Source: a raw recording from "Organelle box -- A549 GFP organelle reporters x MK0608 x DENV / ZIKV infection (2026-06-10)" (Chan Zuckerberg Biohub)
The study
Live A549 human lung adenocarcinoma cells carrying one GFP organelle marker and one mCherry virus reporter are filmed with or without virus, and with the antiviral MK-0608 (blocks viral genome replication) or its solvent DMSO.

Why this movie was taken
It is one of 16 fields of well C2 (dengue virus, DMSO vehicle), part of a collection comparing organelles and reporter across infection and drug conditions; it was not chosen for what it shows. Top left: GFP-TOMM20 (mitochondrial outer membrane). Top right: label-free phase, one plane. Bottom left: mCherry reporter pAL40 (dengue infection sensor). Bottom right: merge, GFP green, mCherry magenta. Not from the record: such sensors are generally anchored in the endoplasmic reticulum and move to the nucleus once viral protease cuts them. Four frames, at 0, 6, 12 and 18 h after the first; filming began a few hours after virus was added, dose not given. 0.352 µm per pixel, spinning-disk confocal. GFP is a maximum projection that may miss part of the cells' depth. Gamma 0.7, fixed contrast; bright parts can saturate. No bleaching, drift or focus correction. Cells can move, divide or detach unseen between frames.

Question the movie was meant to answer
Do the sensor's distribution, the mitochondria and the cells change over 18 h in dengue-exposed, vehicle-treated cells, and if so, when and in which cells?

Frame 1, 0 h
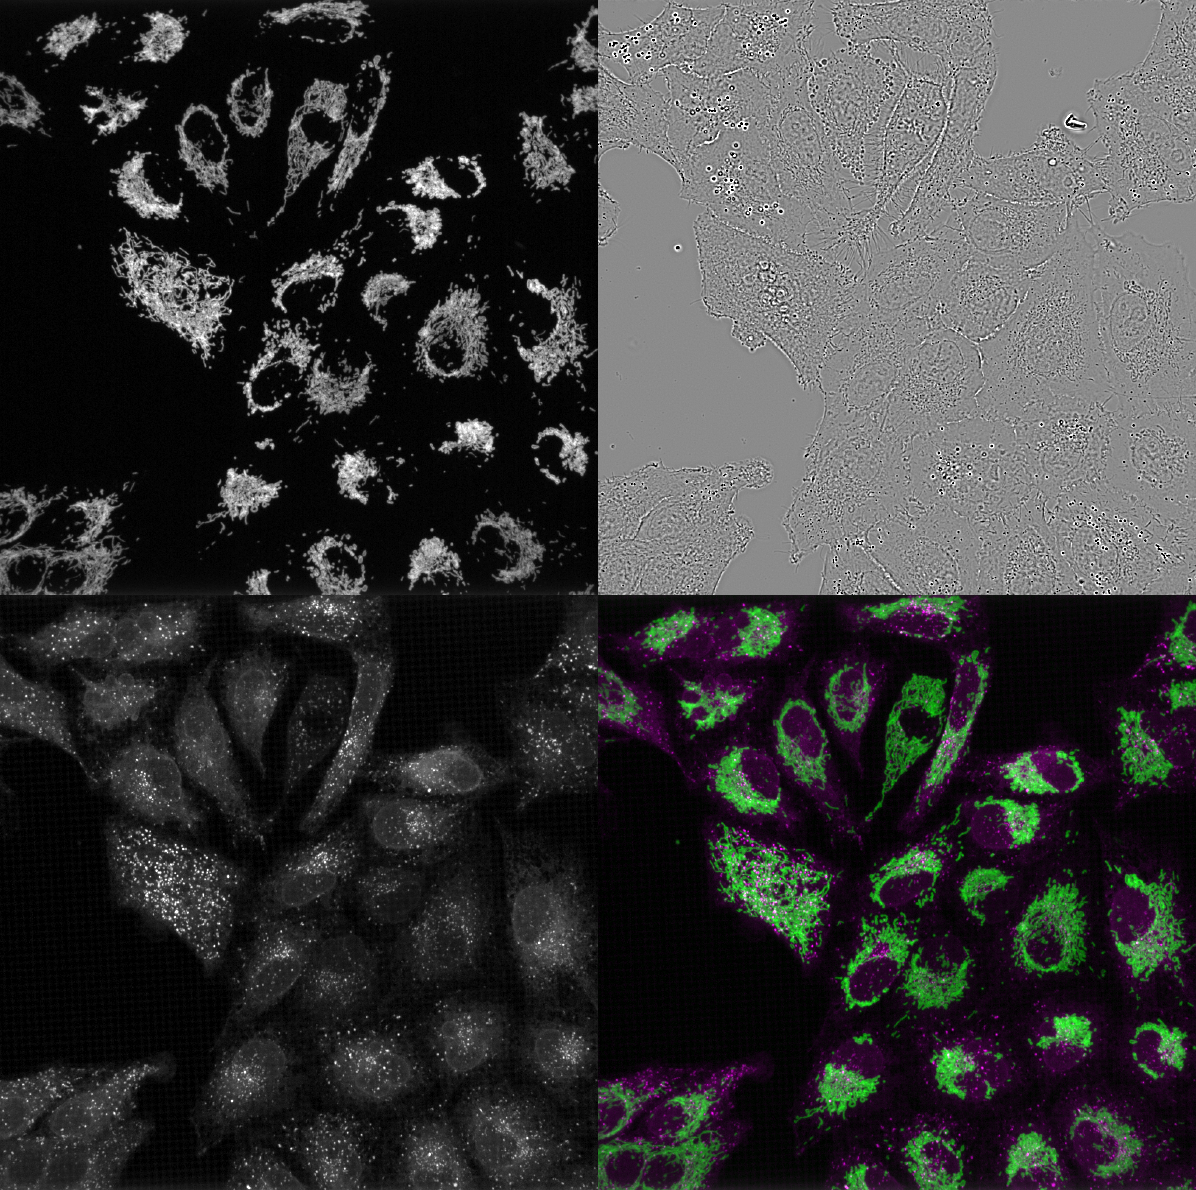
These A549 lung carcinoma cells are hosts in which dengue virus, once inside, translates and copies its RNA genome at the endoplasmic reticulum (ER). The viral NS2B-NS3 protease cuts the viral polyprotein there. If the sensor follows the usual design, that protease also frees mCherry from the ER so it can enter the nucleus, and nuclear gain would report protease activity rather than virus particles. DMSO should leave replication unblocked. GFP-TOMM20 tests whether mitochondria, which supply ATP and host antiviral MAVS signalling, are remodelled as well; other work is divided, with dengue reported to elongate them (reviewed in PMC6963221) or, by cleaving mitofusins, to impair their fusion (PMC4696832).

At this point the cells look healthy: they are flat, adherent and in patches, with no obvious rounding or blebbing. Most hold thread-like or short rod-like mitochondria packed beside or around the nucleus, while one large cell at a patch edge spreads its network widely. The sensor is mostly a cytoplasmic haze with puncta, and some nuclei have a faint rim, as expected for ER-linked protein and as in uninfected cells. The puncta are probably lysosomes holding acid-resistant mCherry. Several nuclei carry weak signal, but none stands out strongly, so clear sensor activation is not evident. The rims outline an already multilobed nucleus in one small cell. Expression varies: one spindle-shaped cell has roughly a third of its neighbours' sensor, so its response would be faint.

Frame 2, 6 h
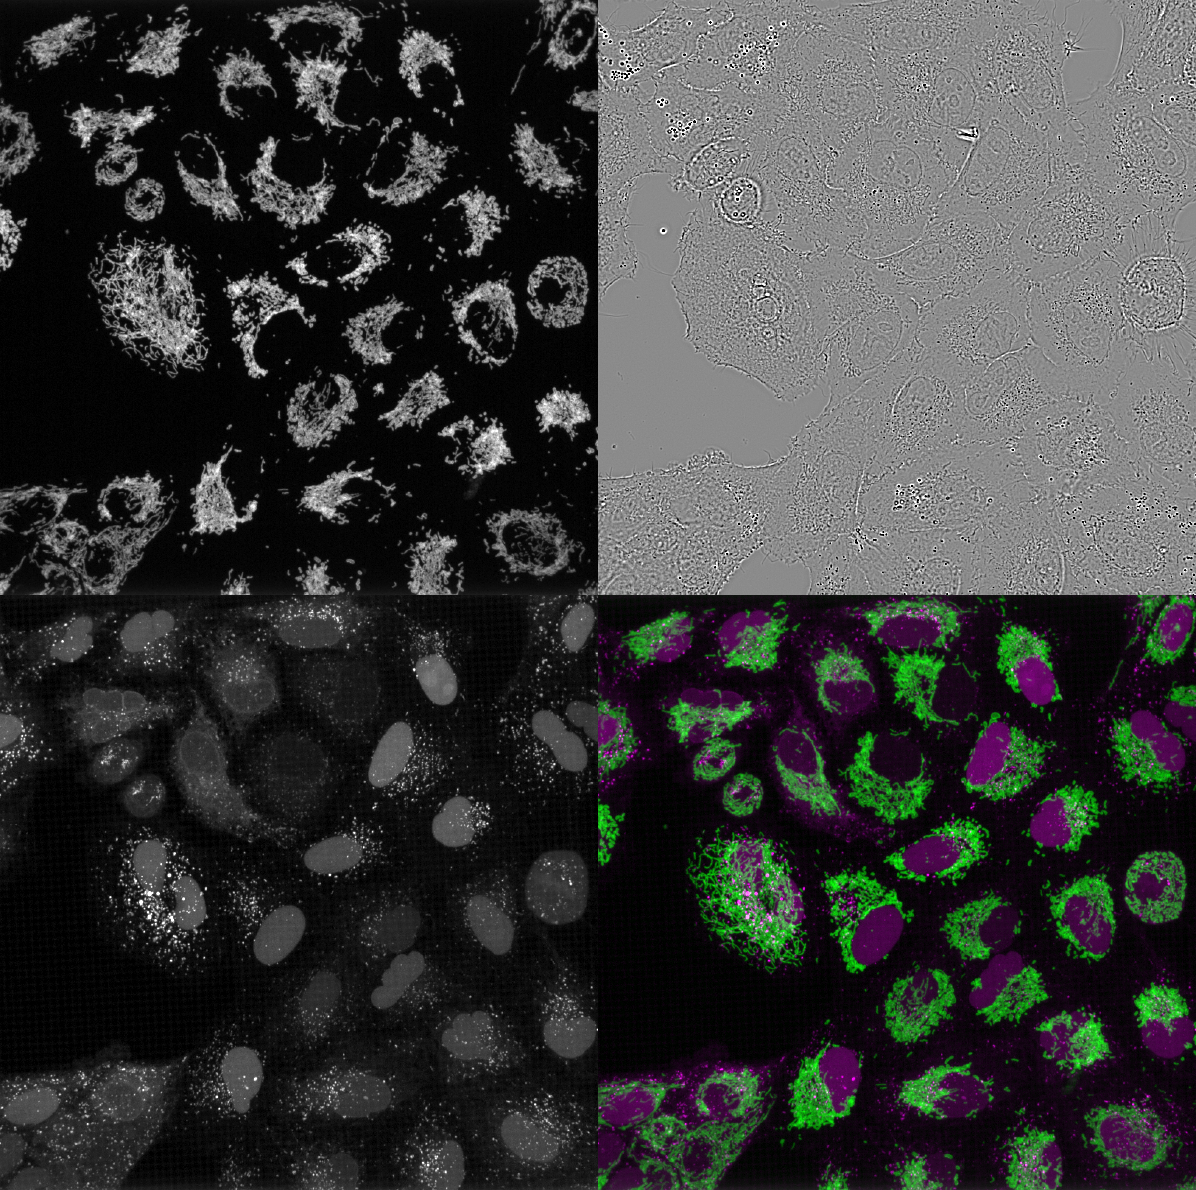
Between 0 and 6 h, the sensor moved into the nucleus in most cells, about two-thirds of them. Nuclei now fill with mCherry while the cytoplasmic haze fades, indicating relocation rather than simply more expression. This is what viral protease freeing an ER-anchored sensor would produce, and uninfected fields filmed alongside keep their haze, so viral protein is probably being made in many cells. The puncta persist, which fits a lysosomal pool that cannot reach the nucleus. The response is uneven: the elongated cell, a neighbour with a clear nuclear rim, the small cell with the multilobed nucleus and part of the lower patch keep cytoplasmic sensor, so they are probably uninfected or lagging, while two weak expressers remain hard to score.

Mitochondria are still mostly thread-like and gathered beside nuclei, including in the large edge cell, whose two nuclear profiles are now labelled. Sensor activation therefore came without consistent mitochondrial elongation or fragmentation. Most cells stay spread, and the patches have closed over about half of the open ground. A rounded cell with retraction fibres is probably in mitosis; its mCherry spreads evenly through the cell, as expected once the nuclear envelope opens. Two small adjacent round cells sit where one droplet-rich cell with a single oval nucleus lay at 0 h, and droplets are still visible in one of them, so they are probably its daughters; they too have not activated the sensor.

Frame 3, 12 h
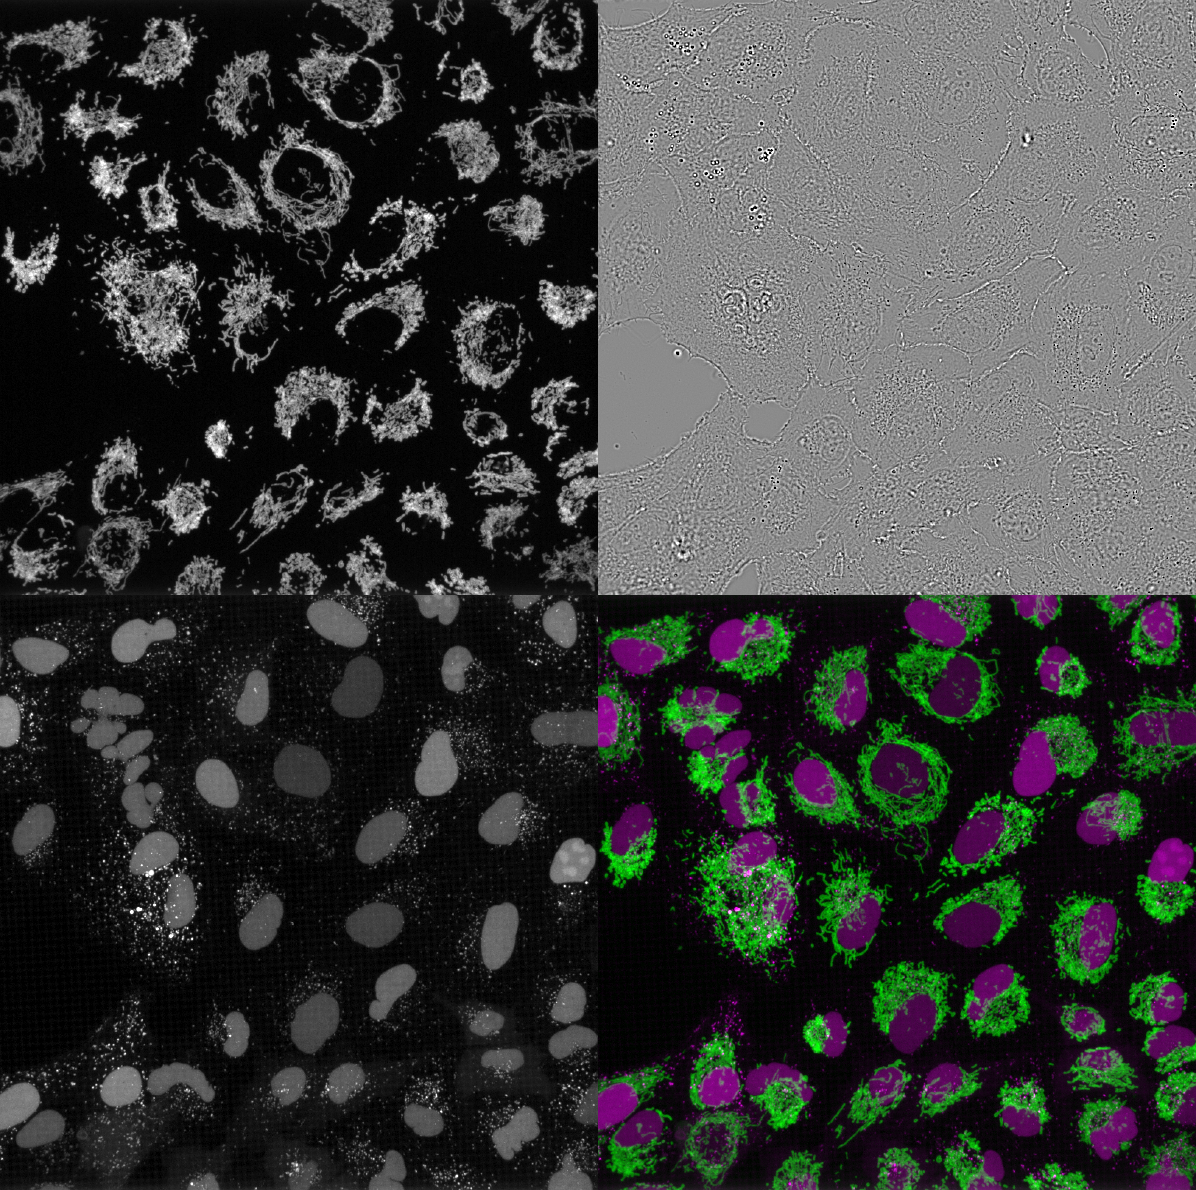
Sensor activation has now reached nearly every cell, including laggards. The elongated cell that kept its sensor in the cytoplasm at 6 h now has a bright nucleus and little haze, so it was probably late rather than uninfected. Two weak expressers beside and above it now show dim but distinct nuclei, about three times brighter than at 6 h, so low brightness reflects low expression, not absent cleavage. This fits viral protease building up at different times; uninfected fields show no such shift, although viral protein itself is not imaged. Several cells in the lower patch still show a smooth cytoplasmic haze. Most have clearly labelled nuclei, and some lie as small side-by-side pairs, so they may be new daughters re-importing freed mCherry after mitosis; one without a distinct nucleus could be dividing or only partly activated.

The large edge cell's mitochondria have become shorter and more clumped around its two nuclei, but a weak expresser has long threads encircling its nucleus and the edge cell's activated neighbour has gained longer threads. Remodelling therefore doesn't track activation uniformly.

Cells have filled more of the gap without widespread rounding. The small round pair has apparently respread, favouring daughters over detachment. Their nuclei are now lobed although their probable mother's was a single oval, which suggests faulty nuclear reassembly; an adjacent cell was already multilobed at 0 h, before its sensor moved, so lobing does not require activation.

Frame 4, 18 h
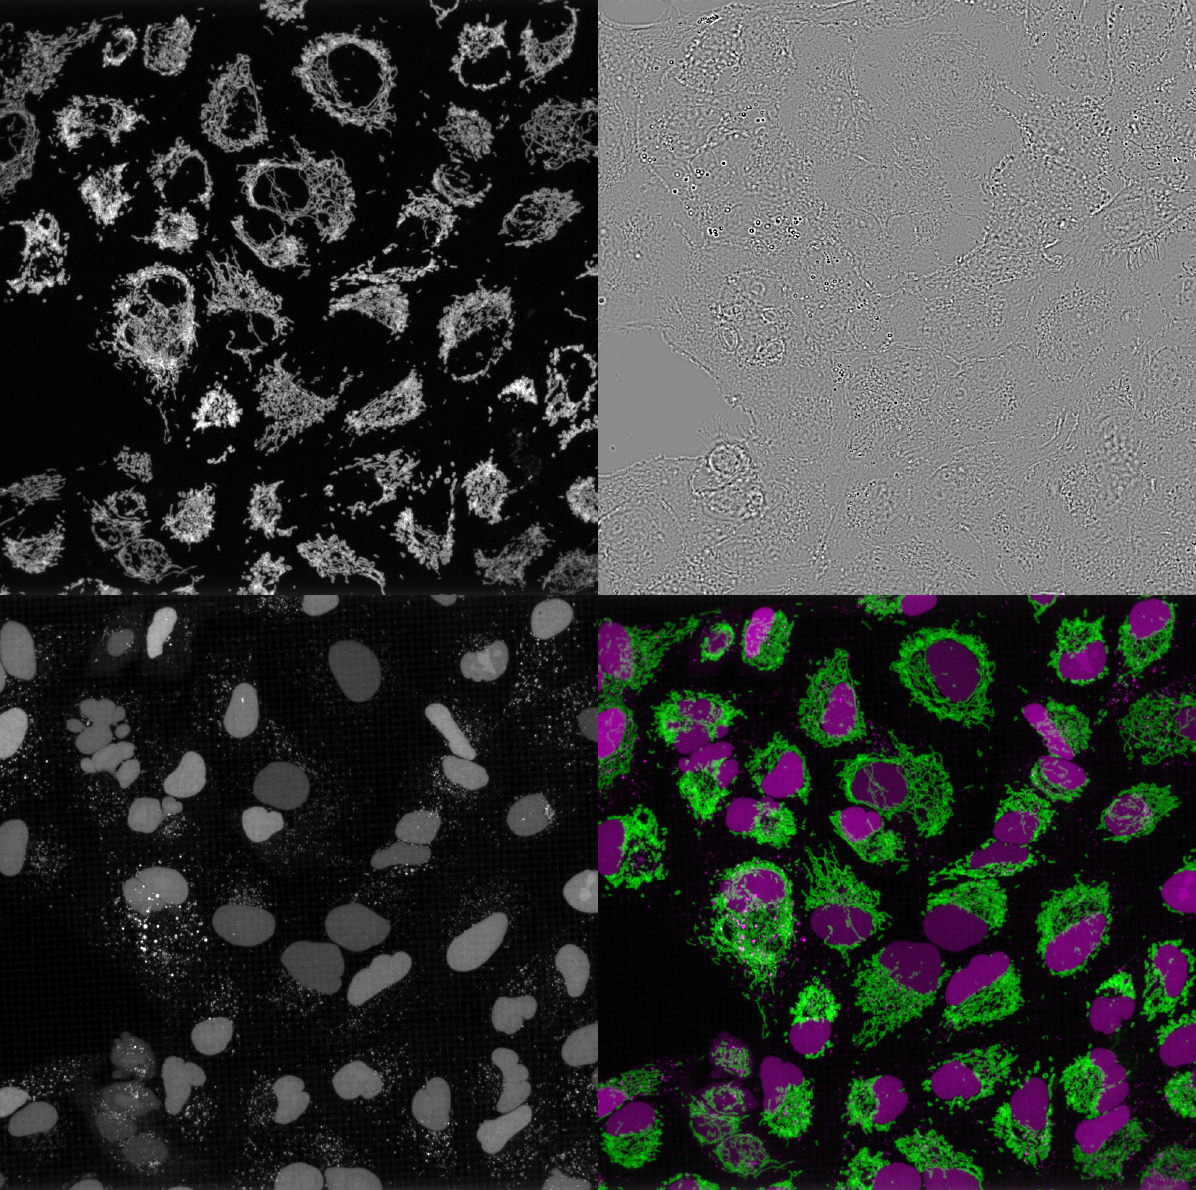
The number of activated cells has reached a plateau. Nearly all nuclei still hold mCherry; they are slightly brighter than at 12 h and the surrounding haze is thinner, as expected if protease keeps cutting new sensor. In the lower patch, a clump of cells keeps dim, diffuse sensor. These cells are raised and partly rounded, with retraction fibres, so they are probably dividing or just divided, letting already freed mCherry spread through the cell; incomplete cleavage or early detachment remain possible.

Mitochondria show no shared change with this plateau. Some activated cells hold short rods and beads, but such cells were present from the start and are common in uninfected fields, while the weak expressers keep long networks, one crossing its nucleus, and the large edge cell's activated neighbour has longer threads than before. Neither general elongation nor general fragmentation is supported.

A few more nuclei look indented or lobed. Faulty division is one explanation; pressure from perinuclear replication compartments is another, but nothing here reports those compartments. The large edge cell has drawn its mitochondria inward. Its nuclear signal is now one two-lobed outline of about 290 square µm, larger than either earlier nucleus (about 190 and 210), so two nuclei pressed together or overlapping are likely and it is probably still binucleate. Most cells stay spread, so activation has not led to widespread detachment.

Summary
Dengue copies its RNA at the ER, where its protease cuts the viral polyprotein. If the sensor follows the usual design, the same cut frees mCherry to enter the nucleus. At 0 h, the sensor was mainly a cytoplasmic haze with puncta and faint nuclear rims. By 6 h it filled about two-thirds of nuclei as the haze faded, which is relocation rather than just more expression. Several laggards, including an elongated cell and a multilobed one, and two weak expressers had nuclear sensor by 12 h. At 18 h nearly all nuclei were labelled, except that a rounded lower-patch clump held diffuse sensor, probably because its cells were dividing or just divided.

Mitochondria showed no general change. The large edge cell's became shorter and more clumped from 12 h, but its activated neighbour gained longer threads, and short rods were already present in some cells at 0 h. Cells stayed mostly spread and filled much of the open ground. A rounded cell and a small pair at 6 h suggest continued division, without visible mass death.

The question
The movie answers this partly. The sensor clearly changes: most cells switch between the 0 and 6 h frames, laggards switch between 6 and 12 h, and at 18 h the number of activated cells has levelled off. Exact onset is lost in the six-hour gaps. In two uninfected fields, one with DMSO and one with MK-0608, the sensor kept its haze for 18 h, so relocation follows virus exposure. In two dengue fields with MK-0608 it came later, mostly at 12 to 18 h, so the drug appears to delay rather than abolish it; this is one well per condition. In other cells with a similar ER-anchored sensor, translocation began about 8 h after infection and was absent without virus (PMC9640912). Protease activity is therefore the likely cause, though viral protein is not imaged. Mitochondrial length measures did not differ clearly over time or from uninfected fields, so the edge cell's change cannot be tied to dengue. Cells crowd and stay attached.

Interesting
1. Refractile droplets, prominent in several cells at 0 and 6 h, look sparser by 18 h. If they are lipid droplets, cells may be burning stored fat; dengue-induced autophagy depletes lipid droplets in other work (PMC3185800). Confidence is low: phase is one plane, its contrast also falls, and another dengue field regained its bright droplet-like contrast at 18 h. Test with a lipid dye and autophagy inhibition.

2. Multilobed nuclei cluster beside the large edge cell. One cell was multilobed at 0 h, before its sensor moved, and a probable mother with one oval nucleus gave two daughters with lobed nuclei by 12 h. This favours faulty division over pressure from replication compartments, at least here. Whether infection raises its frequency is unknown, because uninfected nuclei are poorly outlined. Test with a DNA and lamin marker and frequent imaging.

3. Sensor puncta become fewer between 12 and 18 h, in the large edge cell (about 290 to 160) and across the field (about 2,600 to 1,800). A second dengue field also fell, while two uninfected fields did not drop appreciably. Freed sensor may escape ER turnover into lysosomes, starving the pool, or lysosomes may merge. Confidence is moderate for the change, low for the cause. Test with a lysosome marker and an uncleavable sensor.

